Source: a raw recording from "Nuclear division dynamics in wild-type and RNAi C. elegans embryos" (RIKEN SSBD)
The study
A collection of 3D time-lapse DIC recordings of early C. elegans embryos, either wild type or with one gene silenced by RNAi, made to measure nuclear division dynamics.

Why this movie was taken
It is one recording of the collection, an embryo after RNAi of gei-4 (W07B3.2). The record lists another gei-4 RNAi embryo and several wild-type (N2) embryos filmed in the same way. Nobody chose this recording for what it shows, so it may be uneventful. Imaging is label-free DIC: there is no fluorescent marker, and grey levels reflect optical relief, not the amount of any molecule. The six panels are six focal planes of the same embryo, 3.5 µm apart, in reading order, so a nucleus can pass from one panel to the next. Scale 0.158 µm per pixel. There are 179 frames, 40 s apart, from 0 to 118.7 min; time zero is the start of the recording, and time since fertilisation is not recorded. Anterior is not marked. Each frame was shrunk and divided by its median brightness, so overall brightness changes over time cannot be interpreted. 21 frames are missing from this copy and are black.

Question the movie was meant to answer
When and where do nuclei divide in an early embryo after gei-4 RNAi, and does this differ from wild type?

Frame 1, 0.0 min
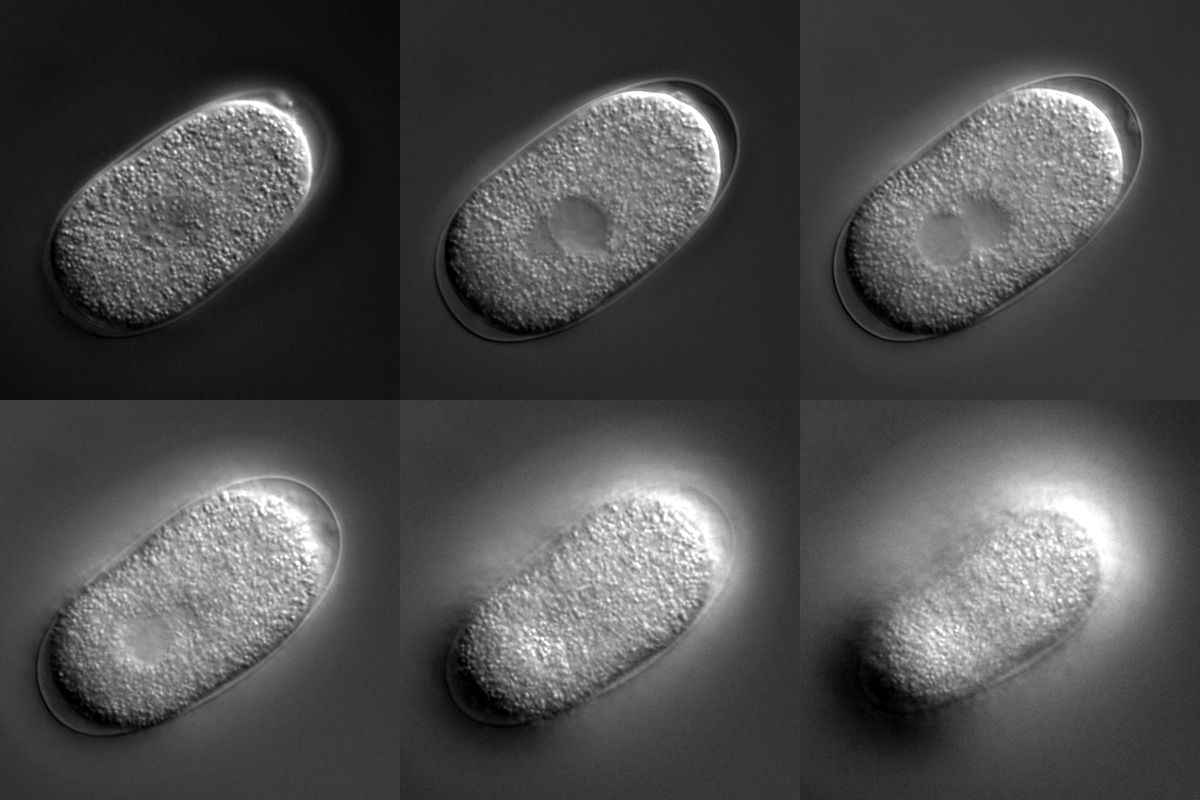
This is a one-cell C. elegans embryo inside its eggshell. Normally the sperm brings centrosomes and sets the posterior pole, while the oocyte pronucleus migrates along sperm-aster microtubules to meet the sperm pronucleus. Dynein-dependent pulling then centres and rotates the pair, the envelopes break down, and a posteriorly displaced spindle cuts the zygote into a larger AB and a smaller P1, which then divide asynchronously. gei-4 is named for binding GEX-3, part of the WAVE actin-regulatory complex. The recording asks whether silencing it alters the timing or placement of these nuclear divisions.

At time zero the zygote is in late prophase, with its pronuclei already together. Both appear as smooth discs because their envelopes exclude yolk granules, so neither has broken down. They abut in the third plane; one is sharpest a plane above and the other a plane below, so the pair is tilted in depth. They sit off-centre, and pronuclei normally meet in the posterior half, so the nearer end is probably posterior. A small body at the opposite end, probably a polar body, fits that. The cortex is smooth, with no furrow. Centration probably lies ahead, and nothing yet distinguishes this embryo from wild type.

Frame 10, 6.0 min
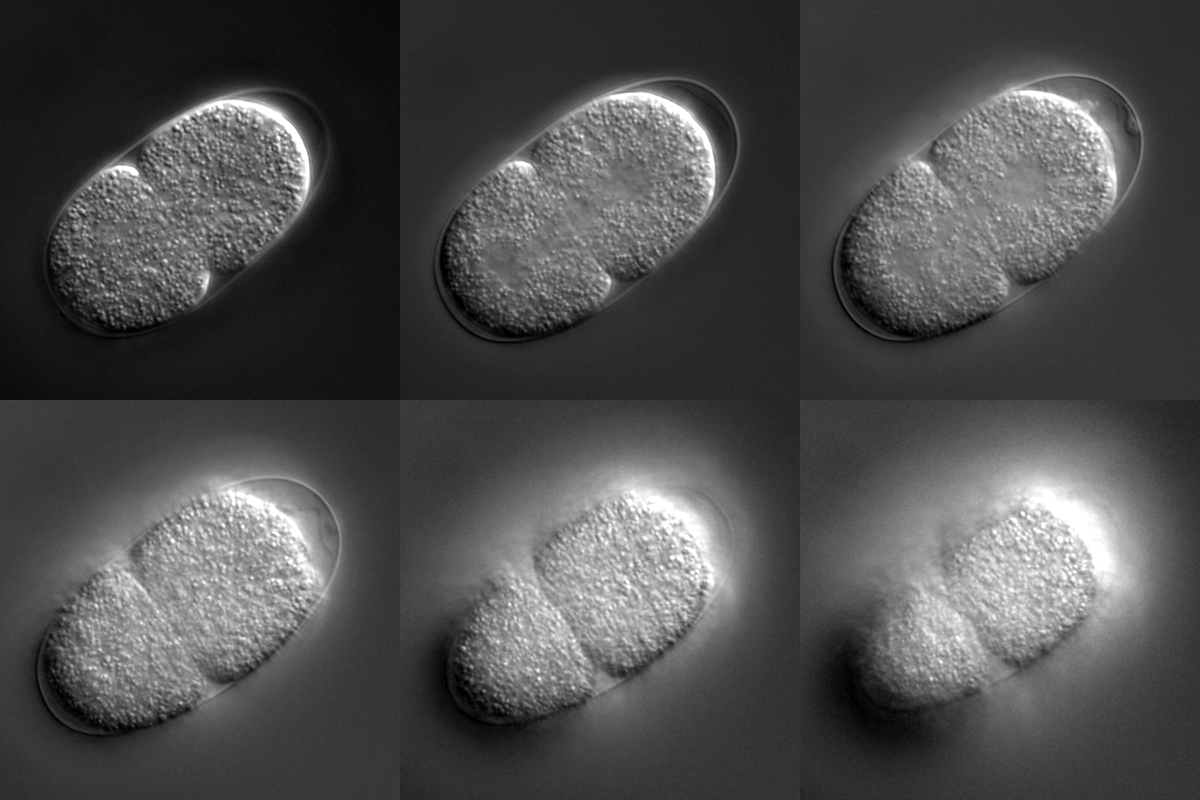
The zygote has gone through mitosis and is now in cytokinesis, dividing into two unequal cells. The pronuclear pair moved inward by 1.3 min, fitting the expected centration. The smooth discs had nearly dissolved by 2.7 min, placing envelope breakdown around then, and the elongated clear zone at 4.0 min is probably the spindle on the long axis. A furrow is present by 5.3 min and much deeper 40 s later, presumably driven by an actomyosin ring positioned by asters and midzone.

Granule-poor areas in each half mark the separated spindle poles, with a fainter one between them at the likely midzone; no reformed nuclei are clear yet. The partition spans the deeper planes while shallower ones stay open, so the ring is closing asymmetrically, as is known in wild type. The larger half lies at the presumed polar-body end, supporting AB there and P1 opposite. Polarity and spindle displacement thus appear to work after gei-4 RNAi.

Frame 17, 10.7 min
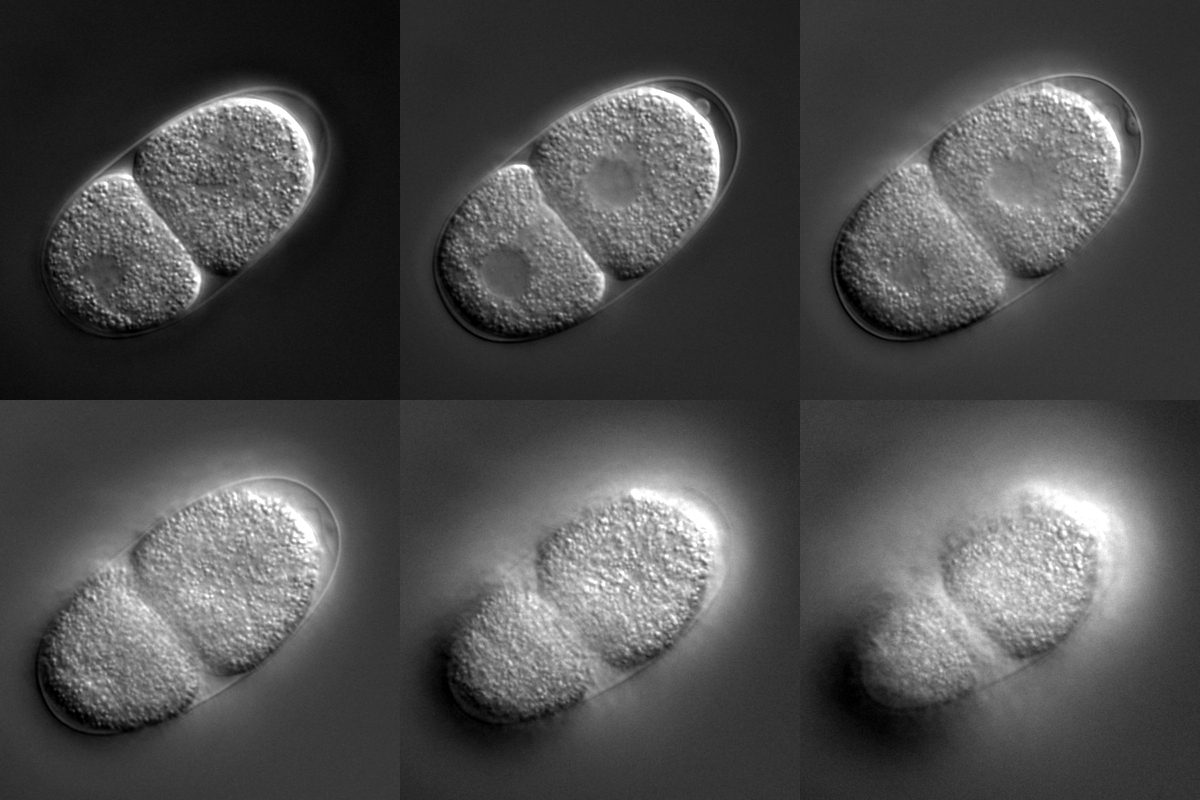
The first division has finished, and AB and P1 are now in interphase, each with a single rebuilt nucleus. By 7.3 min the partition crosses the upper planes that were still open at 6.0 min. In P1 a clear area is stretched into a bar across the division axis, with another nearer the partition. The outer one is probably the flattened posterior spindle pole, known in wild-type telophase, and the inner one the chromosomes rebuilding an envelope.

Compact round nuclei are present by 9.3 min and larger by 10.7 min, as expected when nuclear import and chromatin decondensation swell them. Early embryonic cycles lack gap phases, so DNA replication is probably under way. The AB nucleus starts close to the partition beside a clear zone, probably its centrosome, and moves toward the cell's centre, presumably drawn by microtubules. Both nuclei look single and regular, arguing against gross segregation failure; the AB–P1 timing difference cannot be judged yet.

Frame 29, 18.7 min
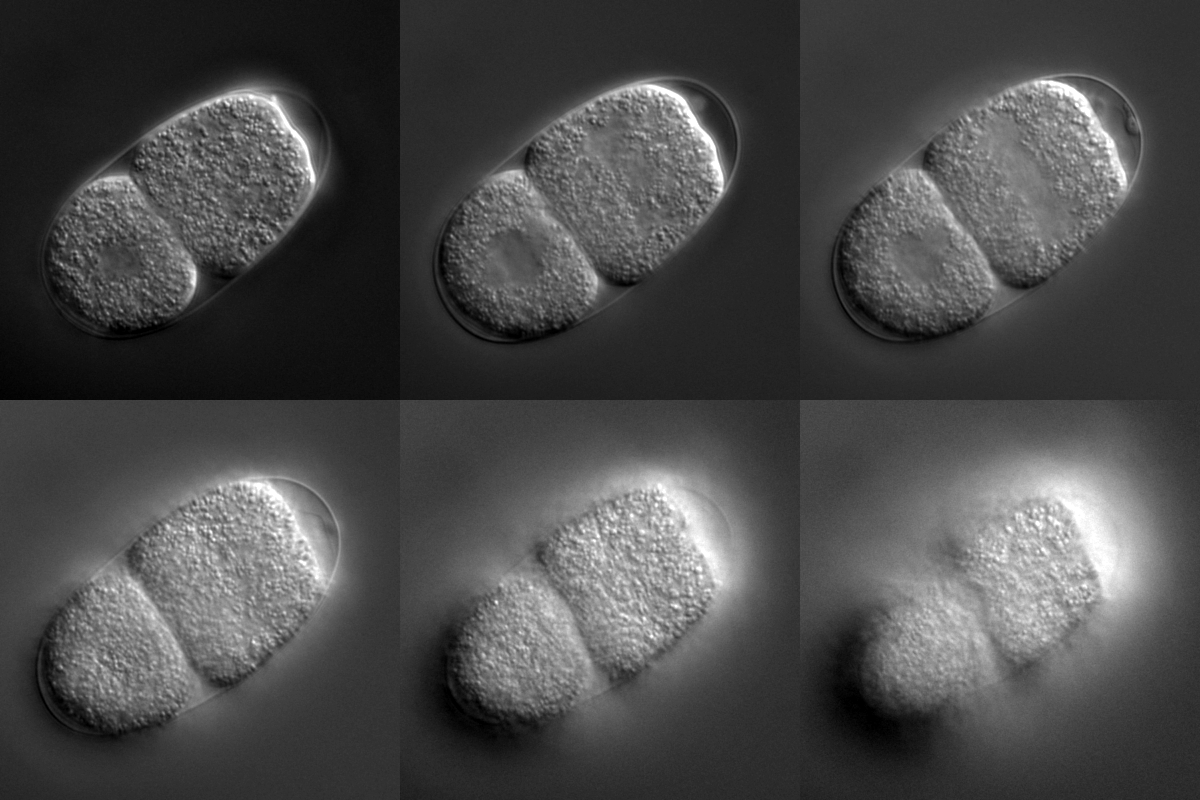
AB has entered mitosis ahead of P1, so the asynchrony of the second cycle is now visible. At 16.0 min AB still has a round nucleus, but by 18.7 min it is gone, replaced by a granule-poor zone stretched across the embryo's long axis. The envelope therefore broke down in between, and the zone is probably the spindle, in or near anaphase. P1 still has a recognisable nucleus with a softened edge, probably in late prophase. In wild type, PAR-dependent differences in cell-cycle regulators such as PLK-1 and CDC-25, plus stronger checkpoint signalling in P1, give AB a lead of about two minutes.

AB first rounds and bulges into P1 around 14.7–16.0 min, as expected from rising mitotic cortical tension, then squares off as its spindle elongates sideways. Its uneven free anterior cortex may mark early furrowing. The P1 nucleus moves from the posterior toward the cell centre, probably as part of nucleus–centrosome centration and rotation, though the centrosome axis is not clear. So far the order and AB orientation look normal.

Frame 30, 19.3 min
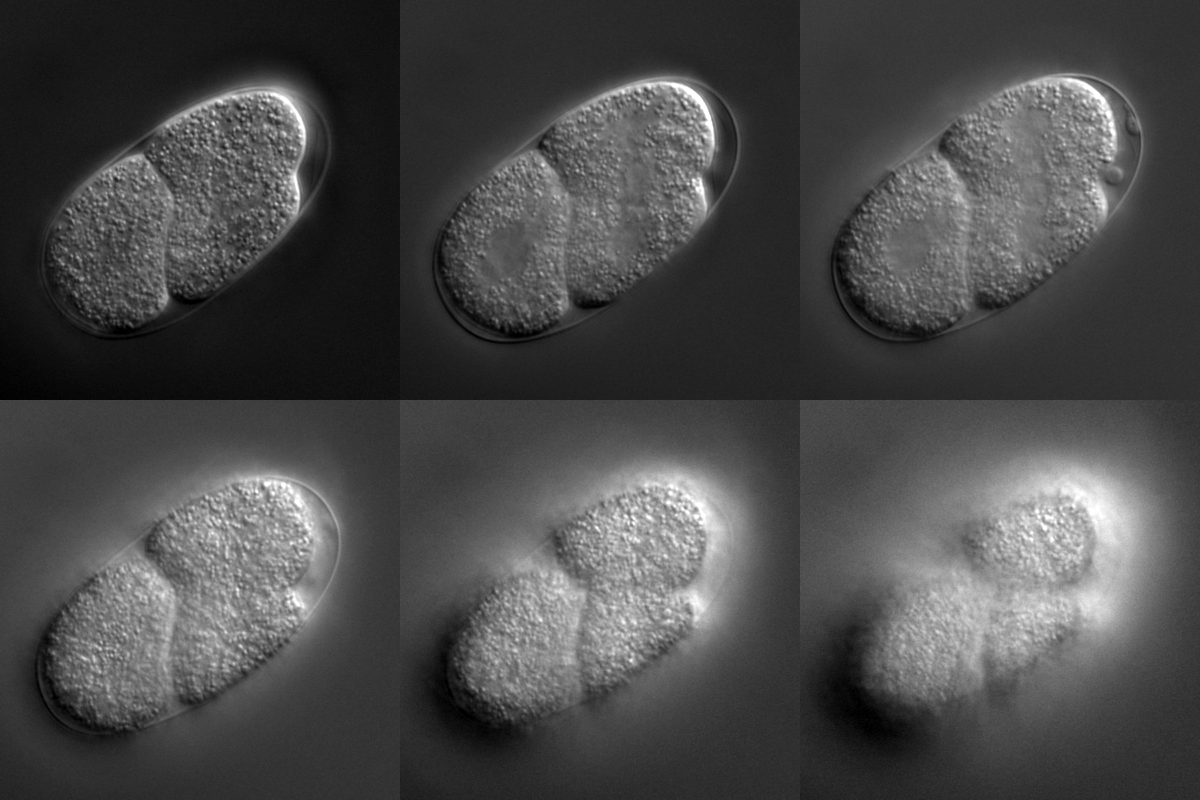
AB is now in cytokinesis, and its division axis is tilting, which begins to set the dorsal–ventral axis. The uneven anterior cortex has become a definite furrow, supporting the earlier hint. It cuts right across AB in the deepest planes but only notches the shallower ones, so ingression is again lopsided in depth. The granule-poor spindle zone has swung from transverse to oblique within 40 s, and the AB–P1 contact has turned with it. One end of AB slides posteriorly along P1 while P1 shifts forward on the other side. In wild type, an elongating anaphase spindle confined by the eggshell skews this way; the posterior daughter becomes ABp and marks dorsal, so the advancing half here is probably ABp.

P1 shows no furrow. Its nuclear area is more angular, with clear cytoplasm drawn out toward AB and possibly posteriorly, suggesting centrosomes near the long axis and envelope breakdown beginning. Nothing departs obviously from wild type.

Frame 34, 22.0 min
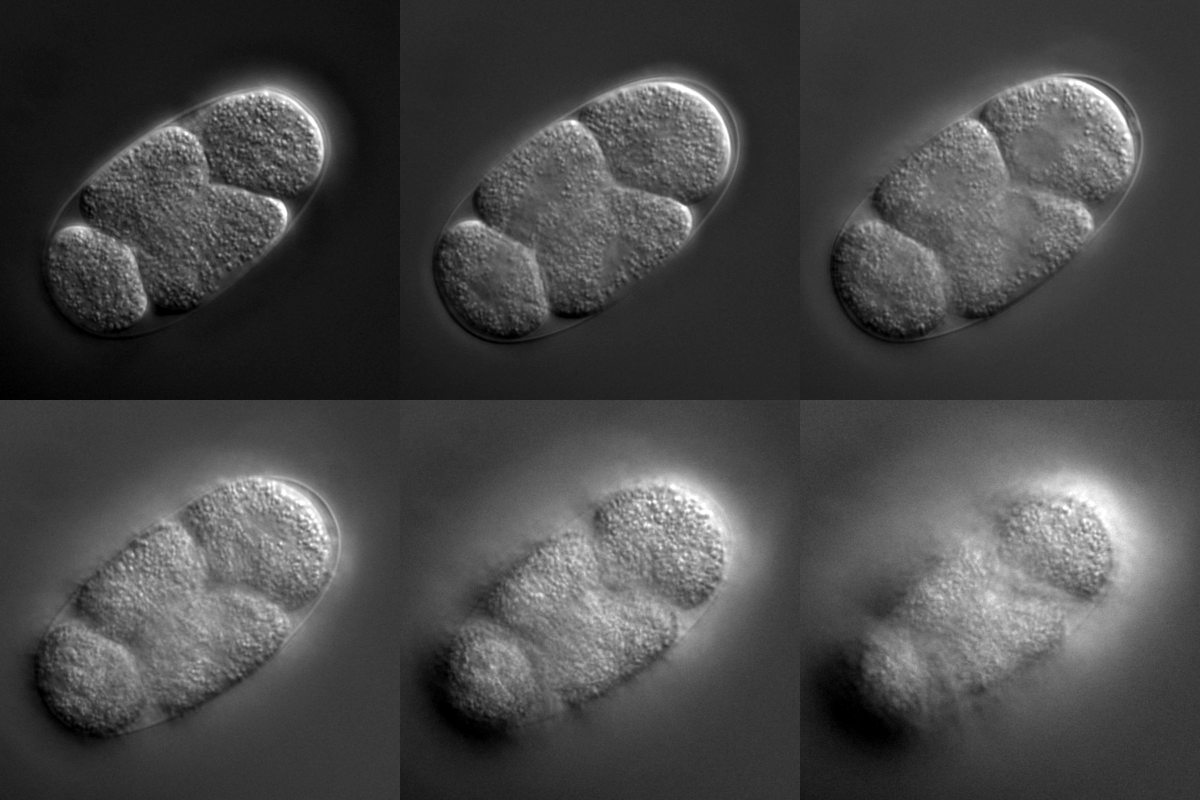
The embryo has reached the four-cell stage. P1 has divided into EMS and a smaller P2 at the posterior, while ABa and ABp have separated. The P1 nuclear area stretches into a granule-poor bar at 20.0–20.7 min along the now-oblique cell, as expected of an elongating spindle. No clear P1 furrow is visible at 20.7 min, but by 22.0 min a partition isolates P2. This speed suggests that at 19.3 min P1's envelope had already broken down, rather than just beginning to.

The spindle's long-axis alignment and smaller posterior daughter suggest that P1 inherited polarity. Its furrow follows AB's by about 1.3–3.3 min, compatible with the wild-type lag.

AB's partition closes through the upper planes as P1 elongates past it, bringing EMS beside ABa and ABp toward P2. The EMS–ABp border is indistinct, probably slanted in depth. In wild type, this arrangement lets P2 signal ABp through Notch and EMS through Wnt. Clear areas in ABa and ABp probably mark re-forming nuclei or asters.

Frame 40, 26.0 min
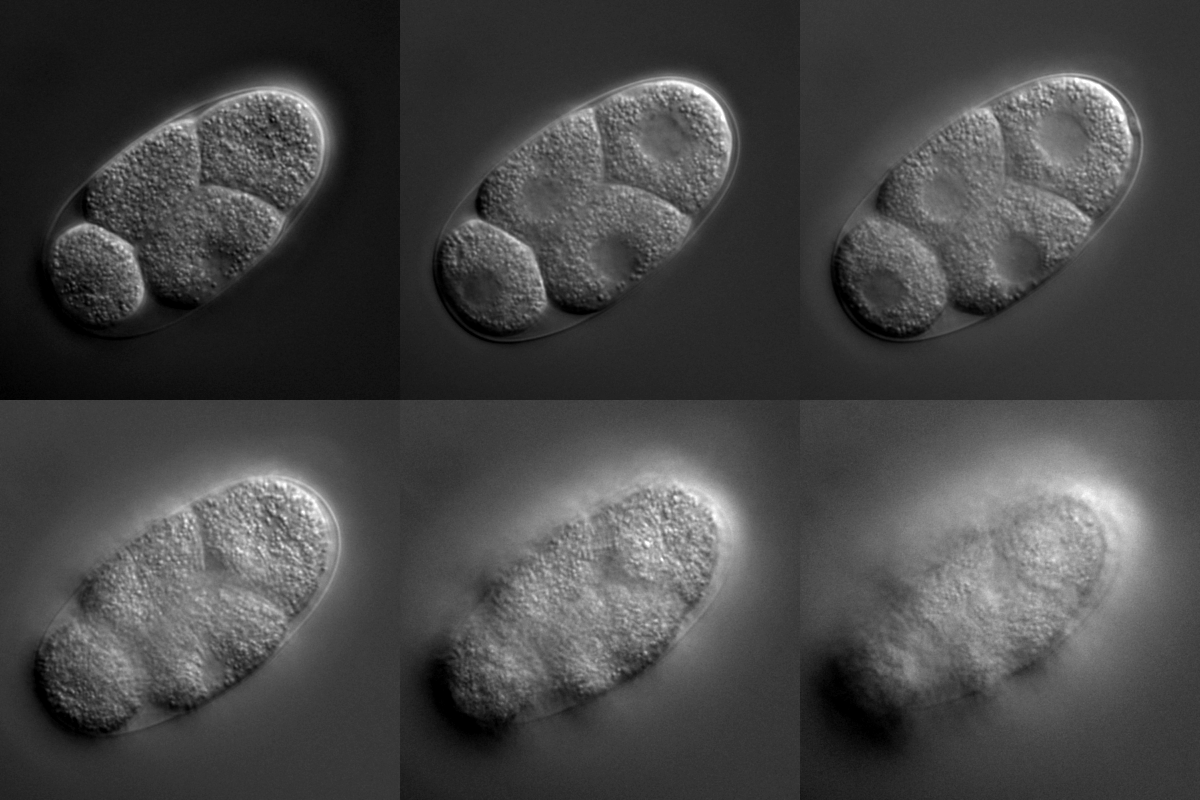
All four cells have now left mitosis and rebuilt a single nucleus, so the embryo is in four-cell interphase. The clear area in ABa is a distinct disc by 22.7 min. That in ABp is still a bar then and rounds up by about 24.0 min, when the EMS and P2 nuclei also become recognisable, so the four cells finish mitosis close together, ABa clearly first. All have enlarged by 26.0 min, probably through nuclear import and chromatin decondensation, with DNA replication presumably under way. ABa has the largest nucleus and P2 the smallest, fitting P2's later start and smaller size. The ABp nucleus has moved from near its contact with ABa toward the cell's middle, probably drawn by centrosomal microtubules.

The cells also press together: the clefts where ABa meets EMS and ABp close into straighter contacts, and wedge-shaped ABp broadens against ABa. Falling cortical tension after cytokinesis and cadherin adhesion probably drive this. The EMS–ABp border remains indistinct, but their separate nuclei support an oblique boundary. I see no clear departure from wild type.

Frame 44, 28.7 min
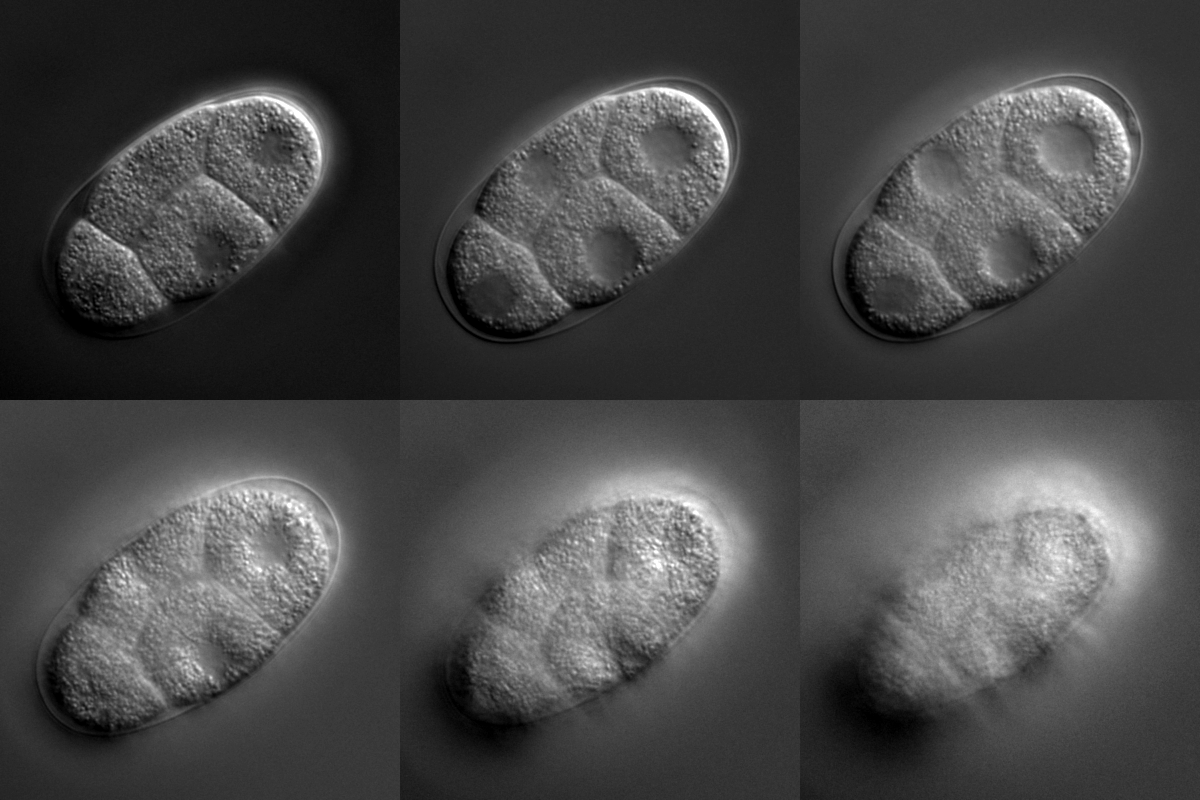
The four cells are compacting while all their nuclei stay in interphase. P2 is still rounded at 26.0 min, with clefts where it meets its neighbours. Between 26.7 and 27.3 min it flattens against them, and by 28.7 min its contacts with EMS and ABp are broad and nearly straight, giving the embryo one smooth outline. The EMS–ABp border, indistinct until now, appears as an arched line by 28.0 min, with ABp bulging toward EMS, so that contact is probably becoming steeper in depth. Low cortical tension at the contacts, helped by cadherin, could produce this, and P2 lagging fits its later exit from mitosis. Space opens inside the eggshell at both ends, so the cell mass has shortened, perhaps spreading in depth.

In wild type, these wider P2 contacts support Notch signalling to ABp and Wnt signalling to EMS, neither visible here. All four nuclei remain bounded, and those of ABp and P2 look larger and clearer, consistent with continued interphase growth. Despite gei-4's link to actin regulators, compaction proceeds without obvious defect.

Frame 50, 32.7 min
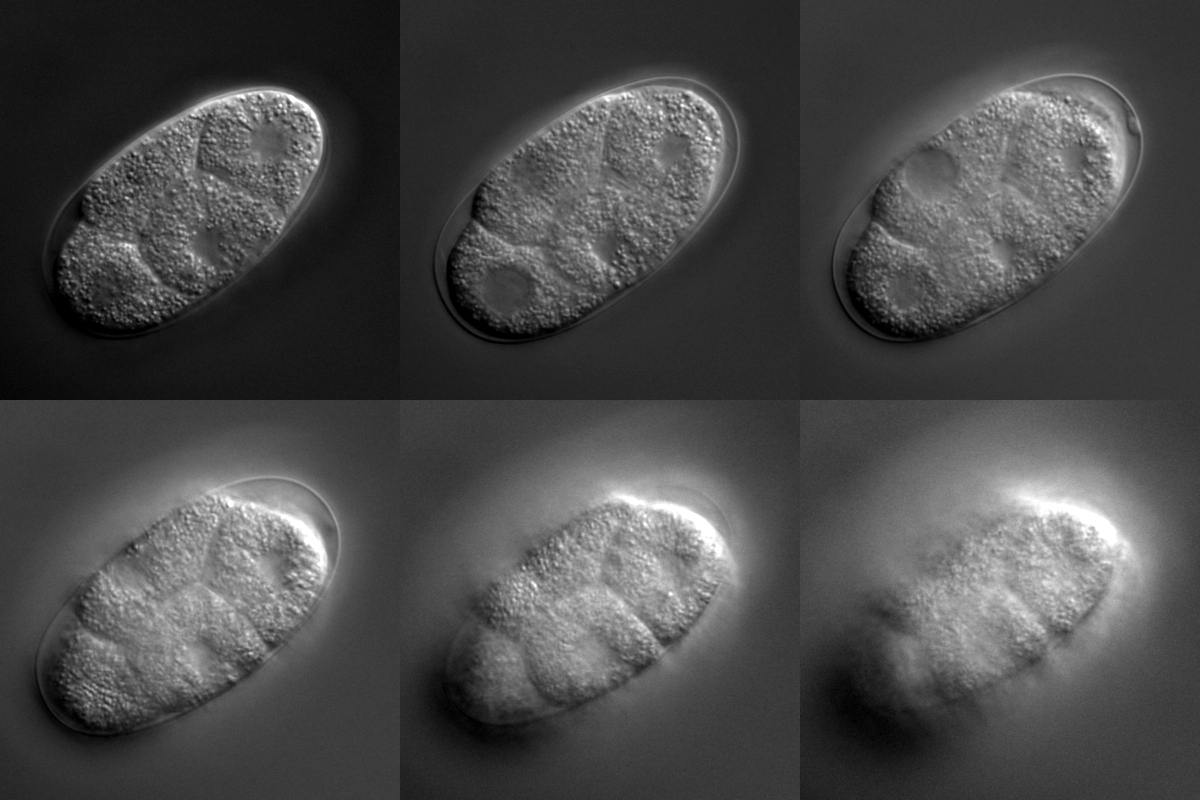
ABa and ABp are probably now in mitosis, with their spindles along the depth axis, while EMS and P2 stay in interphase. Around 31.3–32.0 min the ABa nucleus loses its sharp edge and that of ABp shrinks to a small, poorly bounded clear spot, which suggests envelope breakdown. A spindle seen end-on would look like such a spot rather than a bar, and I see no furrow yet.

Until 32.0 min the contacts change little. Within the next 40 s the whole arrangement changes in depth: ABp appears as a rounded, sharply bounded cell in the deep planes, ABa withdraws from the anterior shell there, and P2 broadens in the first two planes, where its border with ABp becomes curved. The shell itself stays in place, arguing against a simple focus change. Two cells rounding and then elongating along depth would displace their neighbours in this way; rolling of the mass inside its shell is a less likely alternative.

EMS and P2 keep clear, round nuclei. ABa and ABp normally divide nearly together, ahead of EMS and P2, so this order fits wild type, and nothing here needs gei-4 loss to explain it.

